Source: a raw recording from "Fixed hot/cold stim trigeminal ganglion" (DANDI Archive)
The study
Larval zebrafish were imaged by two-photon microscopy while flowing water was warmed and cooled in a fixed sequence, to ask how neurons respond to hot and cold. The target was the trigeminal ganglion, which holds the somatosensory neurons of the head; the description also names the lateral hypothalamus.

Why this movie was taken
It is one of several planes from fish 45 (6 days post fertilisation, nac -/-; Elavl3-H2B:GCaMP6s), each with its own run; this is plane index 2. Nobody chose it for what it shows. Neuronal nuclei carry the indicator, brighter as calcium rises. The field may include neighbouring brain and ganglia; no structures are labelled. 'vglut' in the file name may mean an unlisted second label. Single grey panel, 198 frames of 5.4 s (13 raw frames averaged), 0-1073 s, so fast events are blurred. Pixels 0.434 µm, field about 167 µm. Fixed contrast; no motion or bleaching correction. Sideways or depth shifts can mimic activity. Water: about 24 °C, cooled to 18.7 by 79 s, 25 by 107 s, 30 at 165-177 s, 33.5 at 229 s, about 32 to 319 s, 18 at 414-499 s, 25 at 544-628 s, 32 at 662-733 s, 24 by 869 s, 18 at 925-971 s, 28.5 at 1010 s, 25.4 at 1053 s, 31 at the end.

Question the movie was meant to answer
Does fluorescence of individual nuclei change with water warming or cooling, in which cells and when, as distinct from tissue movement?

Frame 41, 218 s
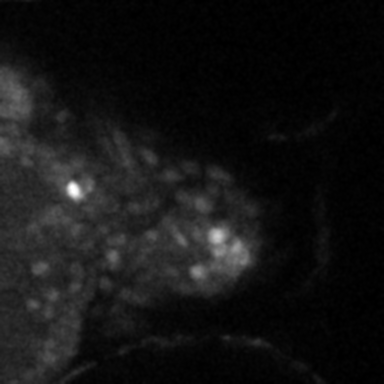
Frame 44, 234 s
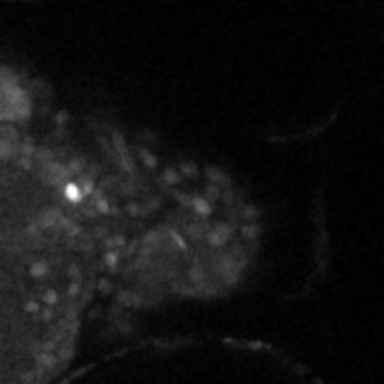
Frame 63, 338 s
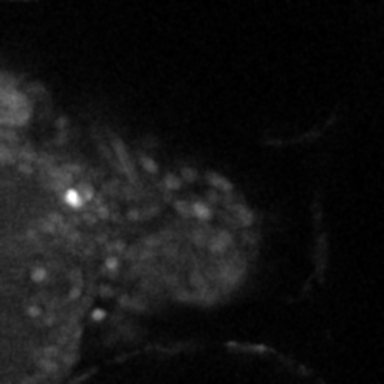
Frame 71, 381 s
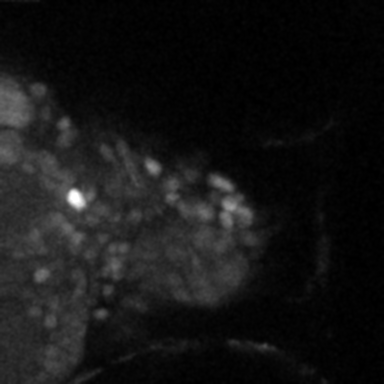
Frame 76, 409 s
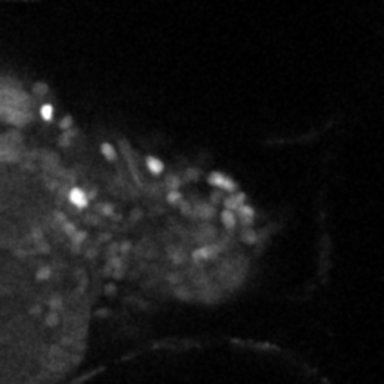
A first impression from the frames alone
A tight patch of ganglion neurons bursts together in hot water, falls silent within seconds, and bursts again without following temperature. Frames and notes: several adjacent nuclei in the same places light within one averaged frame at about 218, 261, 659, 708 and 752 s, more weakly at 735 s, and fade in 5-11 s. Brain nuclei stay steady and the tissue barely moves in most bursts. All occur at about 31-33.5 °C, whether the water is warming, steady or just starting to cool, and none is seen in the cold holds. A simple heat-level or warming-rate sensor would not produce silence between bursts at constant heat. Inference: heat may bring a patch with a shared receptive field to an unstable threshold, or the cells may be coupled. Alternatively, heat-evoked struggling or flow disturbance could excite mechanosensory or lateral-line afferents lying beside the trigeminal cells. Each option would be informative, because a motor or mechanical signal could be mistaken for heat coding in such data.

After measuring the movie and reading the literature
Sensory neurons burst together in hot water
In three baby zebrafish, a patch of neighbouring cells in what is probably the head's main touch-and-temperature ganglion flashed together in brief bursts, 52 of 55 of them in water above 28 °C, usually with a small jolt of the tissue, so the cells may be reporting the fish's own movement rather than heat.

The tests that would settle the cause could not be run: no unaveraged frames, tail tracking, paralysed fish or cell markers. What follows separates what is seen from what is inferred.

Seen: a small patch of nuclei in the probable trigeminal ganglion, which serves touch and temperature in the head, lights up together and fades within a frame or two. In the main movie this happens six times, all above 30 °C, in the same nuclei, up to 2.1-fold over baseline, while the rest of the ganglion and brain hold still in brightness. Cells correlate at 0.85-0.98 in heat, and weakly once bursts are removed. There is no plateau in heat in the main movie, so the patch does not report heat level there as a graded signal.

It repeats in all five other movies, in three fish in all. Of 55 events, 52 are above 28 °C, and the result survives cutoffs from 0.1 to 0.5. Three events are cooler, at 21.6, 24.9 and 27.2 °C. Bursting is most frequent while warming but also occurs in steady heat. Masks were drawn on burst frames, most of them hot; masks of the same shape elsewhere average 0.15-1.34 hot events per movie.

The first reader said the tissue barely moves. That does not stand. The biggest burst falls in the frame with the largest sudden brain shift of the movie. Across movies, 38 of 51 bursts have a raised jerk rank, in hot holds as well as on ramps, although two movies are not significant alone and another jerk measure was not significant in holds. Thirteen bursts show little jerk. Of 21 clear jerks in steady cool or neutral water, none came with a burst, against 5 of 27 in hot water (p 0.06).

Inferred: bursts belong to heat-evoked movement episodes (about 75%). Whether movement excites touch-sensitive cells or a heat volley starts the movement is unknown; I favour the first slightly. Averaging 13 raw frames could make events up to 5.4 s apart look synchronous and hide brief movements, but could not make the location or heat restriction. A lateral-line identity is not excluded.

The record reports no result and no paper was found. The nearest paper opened, PMC10423815, reports spontaneous peaks in zebrafish trigeminal neurons even in paralysed fish, without heat; clustered firing is known in injured mouse ganglia (PMC12140901). What remains new, as far as checked, is the heat-restricted group burst in an intact larval ganglion. The key zebrafish heat paper could not be opened. Repeating the protocol in paralysed fish would decide.

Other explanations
1. Movement feedback (heat makes fish struggle; touch-sensitive afferents fire): for, jerk link in ramps and holds, brief all-together bursts, no tonic heat signal; against, 0 of 21 cool jerks with bursts, 13 of 51 low-jerk bursts, both weak; about 45%. 2. Heat-sensitive volley that triggers movement: for, 52 of 55 above 28 °C and highest rate while warming; against, silences at constant 31.8 °C and 3 cool events; about 30%. 3. Intrinsic or coupled group bursting (gap junctions, glia, vessel): for, correlation 0.85-0.98 and tight edges; against, the jerk link; 5.4 s frames cannot show true simultaneity; about 12%. 4. Lateral-line afferents or efferent drive: no marker; mostly a form of 1. 5. Flow or heater pulses: would explain similar first times on the 33 °C ramp; against, later times differ between runs; no flow record; about 10%. 6. Optical or motion artefact: resolved nuclei stay visible before and after, neighbours and brain unchanged, three fish; about 2%.

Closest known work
Nearest opened: PMC10423815 (passages read). Paralysed 4-dpf zebrafish; trigeminal neurons show strong spontaneous calcium peaks of unknown source, possibly intrinsic or efferent, and mechanical subtypes. Same: phasic peaks in the same ganglion, even without movement. Differs: no heat, and no group bursting in the passages read. PMC9522796 (passages read): neonatal mouse trigeminal ganglion ex vivo; 1.9% of pairs correlated, those lying closer, no wide co-activation. PMC12140901 (passages read): clustered firing of adjacent neurons in injured mouse DRG via vessel movement and Piezo2, none in uninjured DRG. PMC5985529 (Haesemeyer 2018, larval zebrafish heat-evoked swimming): could not be opened, so the most relevant comparison is missing. Left as new, as far as checked: a localised, heat-restricted group burst in an intact larval ganglion, coupled to movement.

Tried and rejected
Measurements against my reading, or mixed: main-movie jerk with a wide brain window was null (rank 0.49, p 0.51), while a tighter window with a local null gave 0.70 vs 0.50, p 0.005. A different jerk measure (unexpected step) was not significant in hot holds (0.62 vs 0.56, p 0.15), but deviation from neighbouring frames was (p 0.0004). Burst size did not track jerk (rho 0.21, p 0.15). Cool jerk comparison at 0.3 px is borderline (p 0.06). Fish 45 plane 1 alone has a higher patch signal in the first hot hold (0.096 vs 0.070 at 25 °C; 0.073 in the second), and fish 48 is lower in cold. In planes 1 and 3 some bursts last over one frame (next-frame ratio up to 0.89). Some control masks reach 7 hot or 7 cool events, so other cells also have transients. Patch cells in the main movie also brighten at about 100-136 s on cooler water. Plane 1 first misregistered by up to 39 px, redone. Averaging 13 raw frames could merge bursts up to 5.4 s apart into apparent synchrony and hide brief movement; it could not create the spatial limits, the heat restriction or the repeats.

